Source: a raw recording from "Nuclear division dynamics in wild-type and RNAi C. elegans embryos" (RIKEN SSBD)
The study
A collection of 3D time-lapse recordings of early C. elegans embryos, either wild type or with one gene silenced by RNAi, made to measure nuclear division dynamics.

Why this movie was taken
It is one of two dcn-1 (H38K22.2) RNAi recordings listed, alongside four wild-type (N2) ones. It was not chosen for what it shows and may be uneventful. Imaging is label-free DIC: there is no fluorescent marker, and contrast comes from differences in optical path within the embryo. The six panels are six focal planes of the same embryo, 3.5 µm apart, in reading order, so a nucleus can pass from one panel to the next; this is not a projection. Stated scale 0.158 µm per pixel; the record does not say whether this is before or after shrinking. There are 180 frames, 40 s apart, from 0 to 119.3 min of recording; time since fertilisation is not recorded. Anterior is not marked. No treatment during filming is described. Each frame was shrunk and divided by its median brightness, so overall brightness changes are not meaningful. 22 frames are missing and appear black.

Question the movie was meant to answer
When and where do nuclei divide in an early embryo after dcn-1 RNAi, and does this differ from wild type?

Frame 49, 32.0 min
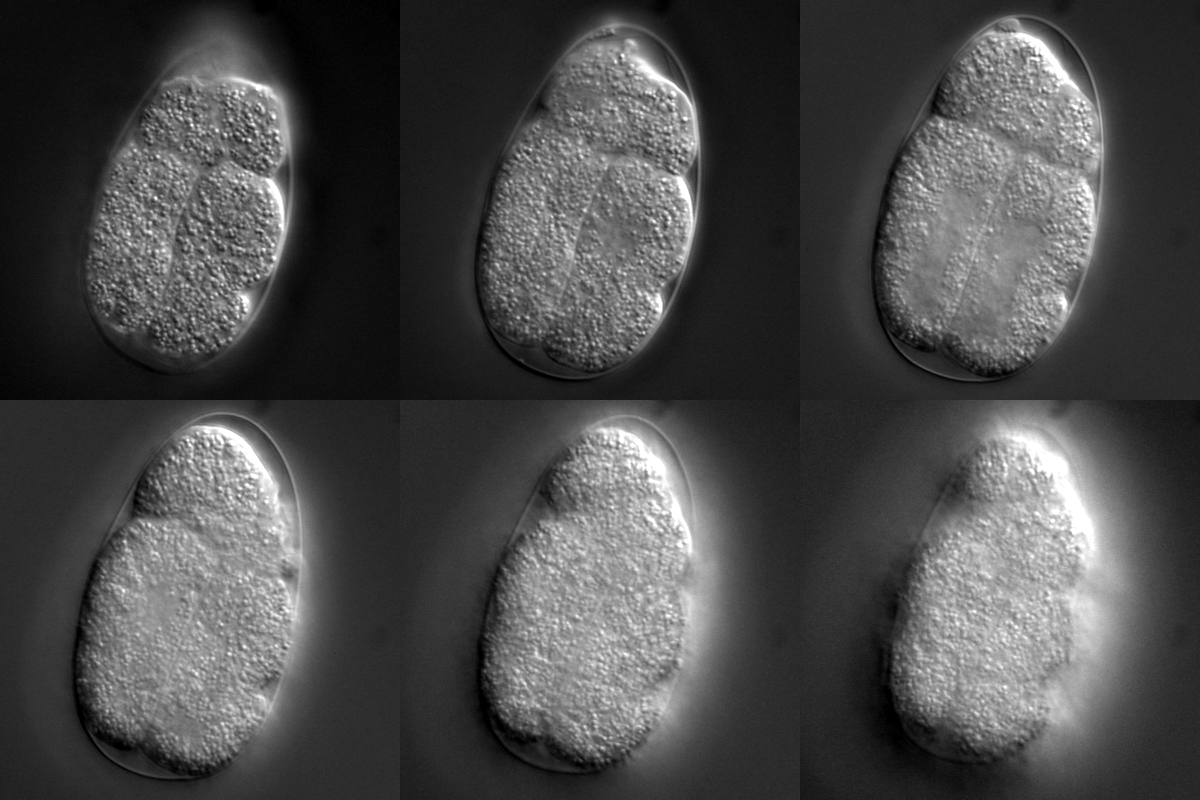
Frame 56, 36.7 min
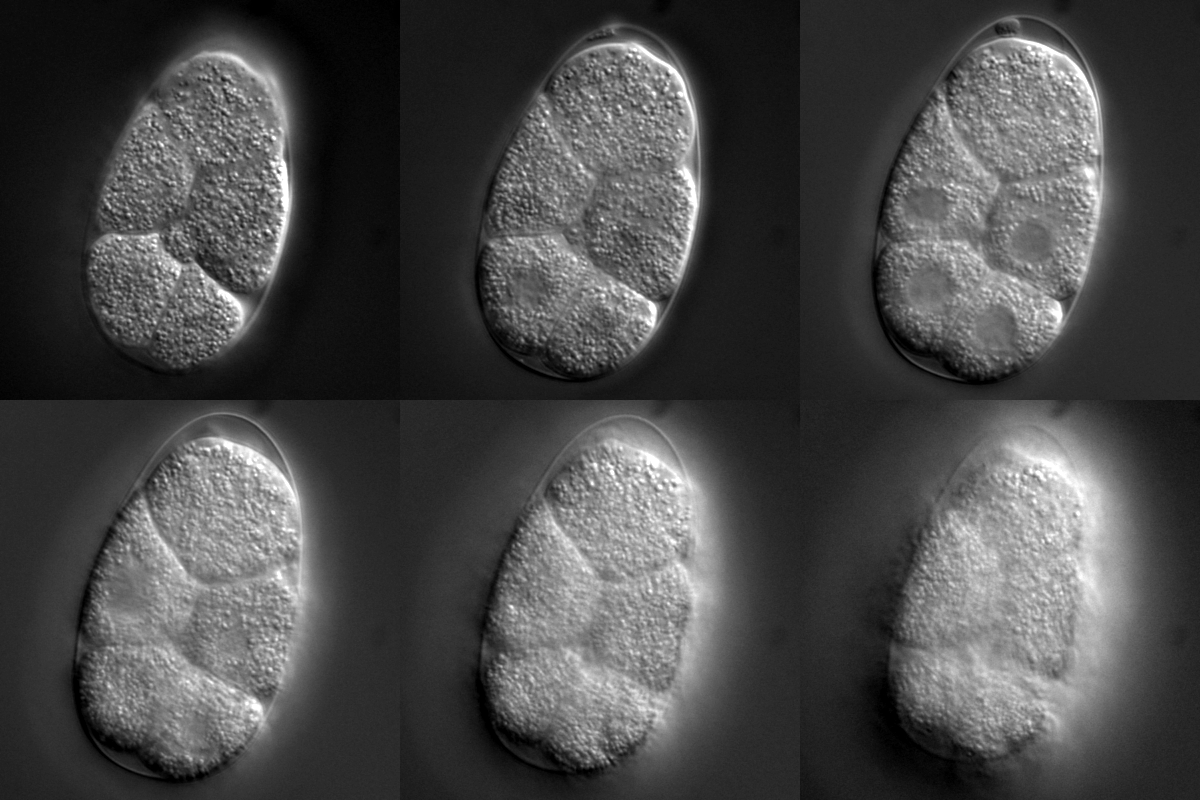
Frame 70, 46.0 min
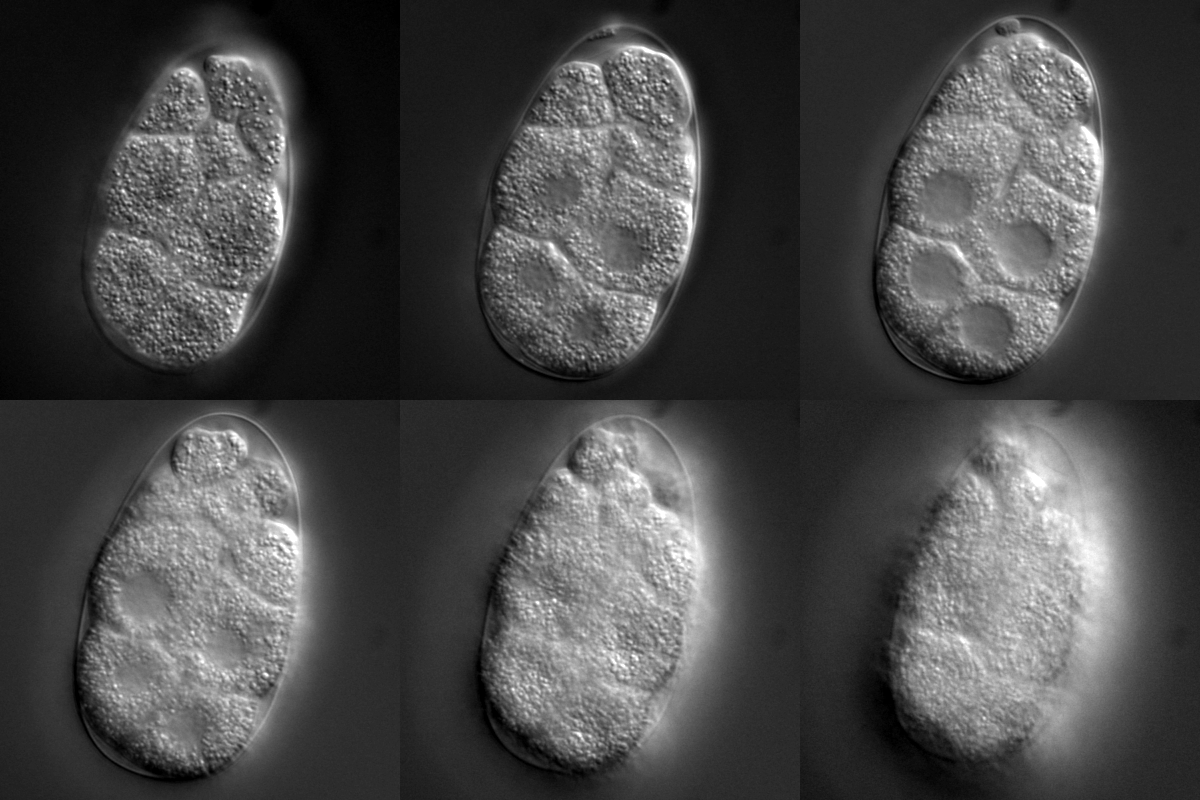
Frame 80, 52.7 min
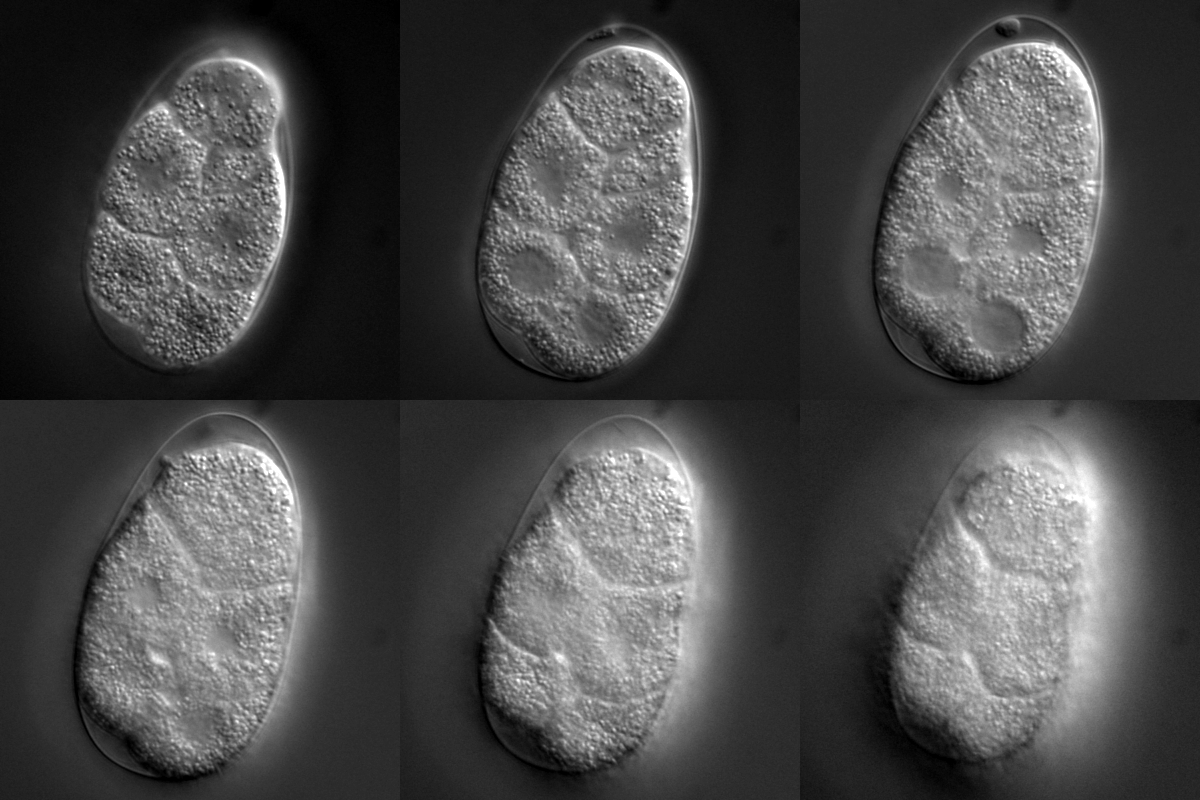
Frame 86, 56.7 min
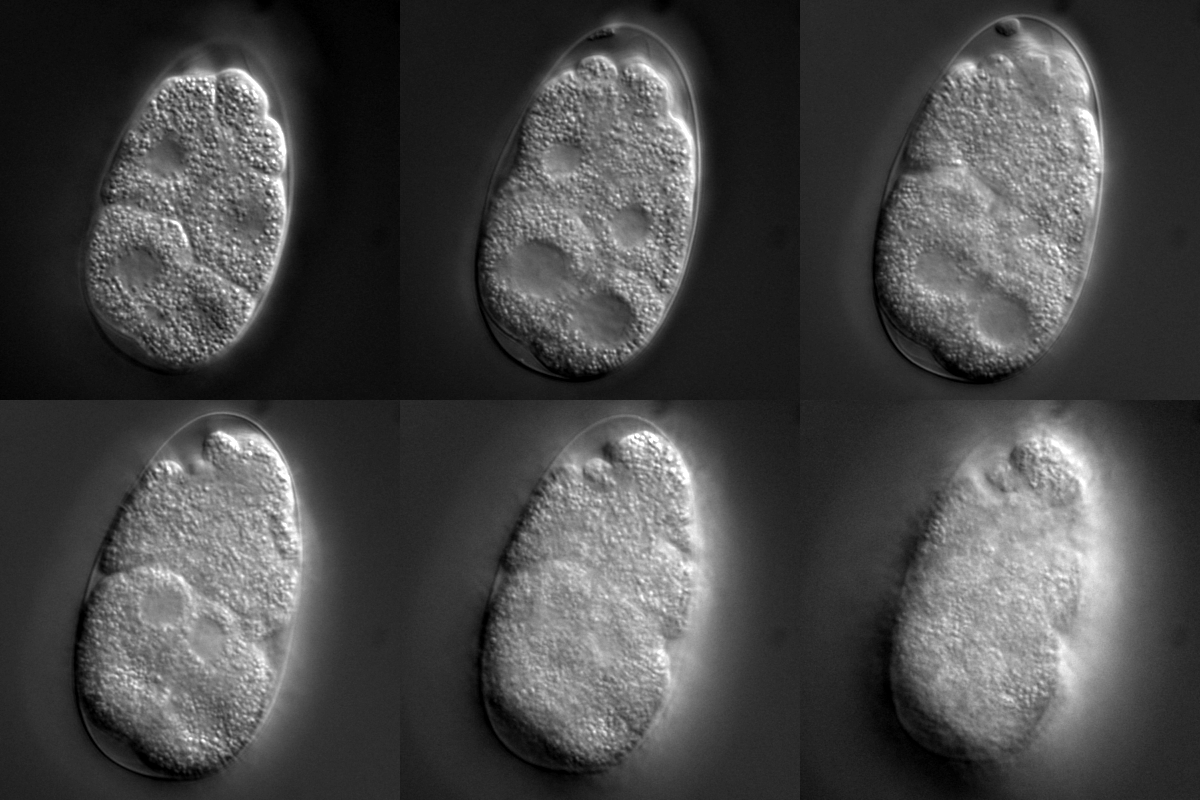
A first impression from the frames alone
The nine-minute front-back lag appears in a single cycle, the one in which the posterior partition is lost, and then stops growing. Frames: all nuclei enter mitosis nearly together at 30-31 min. Next, the anterior pair enters at about 51-52 min and the posterior pair at about 61 min. In the following round the anterior cells enter at about 80 min and the first posterior cell at about 88-89 min. The lag to the leading posterior cell therefore stays near nine minutes, giving similar cycles of about 27-28 min afterwards. A permanently slower posterior clock should widen the gap. The delay coincides with the posterior pair apparently sharing cytoplasm at 38-60 min. Inference: a one-time hold linked to failed cytokinesis or binucleation may explain the lag better than retained P-lineage polarity. The later posterior cells enter up to 98 min, so this applies only to the leading cell.

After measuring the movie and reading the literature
A mis-split worm egg with two posterior-like halves
In one dcn-1 RNAi worm embryo the first division ran sideways at the back of the egg, leaving two equal nucleated cells; the later nine-minute front-back lag may be ordinary slow-posterior timing run twice rather than a pause from shared cytoplasm, but cell fate was not tested and the lag is two to three times that in two comparison embryos.

What is not tested comes first: this is one embryo without a polarity or fate marker, volumes were not measured, and fourth-round posterior cells were not traced to their mothers.

The first reader saw nuclei enter mitosis together at 30 min, nine minutes apart at the next round, and about nine again after that, and proposed a one-time pause caused by two posterior nuclei sharing cytoplasm.

The times are largely right. Two of two nuclei enter at frame 46. The anterior pair follows at 51-52 min and the posterior pair at about 60 min. At the fourth round, four anterior cells enter at 79-81 min, two posterior cells at 90-91 min and two more at 96-98 min. The lag stays near 9-10 min for 2 of 4 posterior cells and reaches about 16-17 min for the others, so 'stops growing' is selective.

The embryo's history offers another reading. The first spindle lies across the long axis near the posterior end; furrows pinch off an anterior piece without a nucleus and split the rest lengthwise into two nucleated sisters. Synchrony at 30 min is therefore synchrony of equal sisters. Each divides along the axis, so front and back nuclei exist only from the next round. The order 4, then 2, then 2 is what two copies of a P1 lineage would give; this is inferred. In two of two timed comparison embryos, the other dcn-1 embryo and one wild type, the posterior daughter of P1 also lags, by about 4-5 and 3 min. The transverse cleavage was absent from all three other movies opened, including the second dcn-1 embryo.

The shared-cytoplasm claim is weak but not excluded. The wall fades at frame 58; separate outlines are back at frames 89-92 without a division between, and each cell builds its own spindle. DIC here is nearly blind to a normal at 130-135°, and the nuclear axis turns towards that band as the wall fades. Yet angle alone fails: the predicted drop is about two-fold, the wall was hard to see at 143-145° and outlines returned at 137-140°. Nuclei also drew together, from 78 to 57 px, before separating to 83 px.

The size of the lag speaks against a plain P1 schedule. It is two to three times that in the comparison embryos, while cycles are about 1.4-1.6 times longer; the sibling's proportions predict about 6 min, not 9. Small cells may contribute. Slower P-lineage cycles are well known, as is dependence on first-division size. Doubled posterior-like timing is about 60% likely; a pause from binucleation about 13%.

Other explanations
1. One-time hold from failed cytokinesis or binucleation (first reader). For: wall not visible at f58-87, nuclear spacing falling to 57 px, a lag larger than in controls, and DIC angle does not fully explain the fade. Against: separate outlines are back before or at mitosis, each cell has its own spindle, a smaller lag occurs in 2 of 2 timed comparison embryos, and 2 of 4 posterior cells slow further in the next cycle. About 0.13.

2. Size only, with no polarity. For: published volume scaling. Against: posterior cells do not look much smaller by eye at f54; volumes not measured. About 0.14.

3. General slowing or damage, lag unrelated to lineage. For: cycles are 1.4-1.6x longer than in other2 and other3. Against: left-right matching and ordered 4, 2, 2 entry. About 0.11.

4. Timing artefact. Below 0.02. The six panels are separate focal planes, not a projection or average, and median scaling cannot move an entry time. Black frames and eye reading add 1-3 frames, not the 13 of the lag. The anterior cells divide along the viewing axis, which makes their entry harder to read. Plane spacing and DIC angle could, however, hide a wall.

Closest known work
Nearest opened: PMC7859328 (passages): P-lineage cells divide more slowly than their somatic sisters, P1 about 2 min after AB, through checkpoint activity and PLK-1/cyclin B3 asymmetry. Same: the posterior sister is late. Differs: normal embryos, small lag, no doubled P1. Left as new: one embryo with this cleavage geometry and a lag larger than in two comparison embryos.

PMC7972452 (opened, passages): AB/P1 asynchrony correlates with relative size, and equalising the first division reduces it. Same: an altered first division resets timing. Differs: AB and P1 are kept along the axis and P1 descendants go faster; the passages I read do not report a transverse cleavage or nucleus-free piece.

PMC4309120 (opened): cycle length scales with cell volume, exponent about 0.41 in C and P and 0.27 in AB and MS. Same: predicts longer cycles in smaller posterior cells. Differs: no mis-oriented zygote division in the passages I read.

PMC4501849 (opened, passages): screen of sister-cell asynchrony; excludes AB, P1, EMS and P2 timings.

PMC7255879 (abstract only, a check, not opened): more CYB-3 in EMS than P2; a lead.

PMC5068946 (opened): its reference list cites Kurz 2005, 'DCN-1 is required for cullin neddylation'. That loss of this pathway leaves MEI-1 and misplaces the spindle is established knowledge; I found no passage on dcn-1 in the text, and its cause here is untested.

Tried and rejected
- Automatic timing of nuclear loss by a smoothness score: clear step at f46 in round 2; failed for both round-3 anterior nuclei; 1-3 frames later than eye reading for the posterior nuclei. Eye-read times used.
- Rim brightness as a shear-axis test: confounded by background; replaced by granule anisotropy, consistent in three movies.
- DIC angle as the whole explanation of the fading wall: not sufficient (see observation details).
- Control C and P3 timing: in other2 one small posterior cell, probably P3, enters at about f106, about 21 frames (14 min) after the probable MS and E at f84-87, against about 25 frames in main. C was not assigned in other2, nor C and P3 in wild type.
- Enlargements in checks could not be shown because the picture limit was reached, so the wall's return was judged from checks only.
- Cell volumes and cell-by-cell round-4 lineage: not done; no calls left.

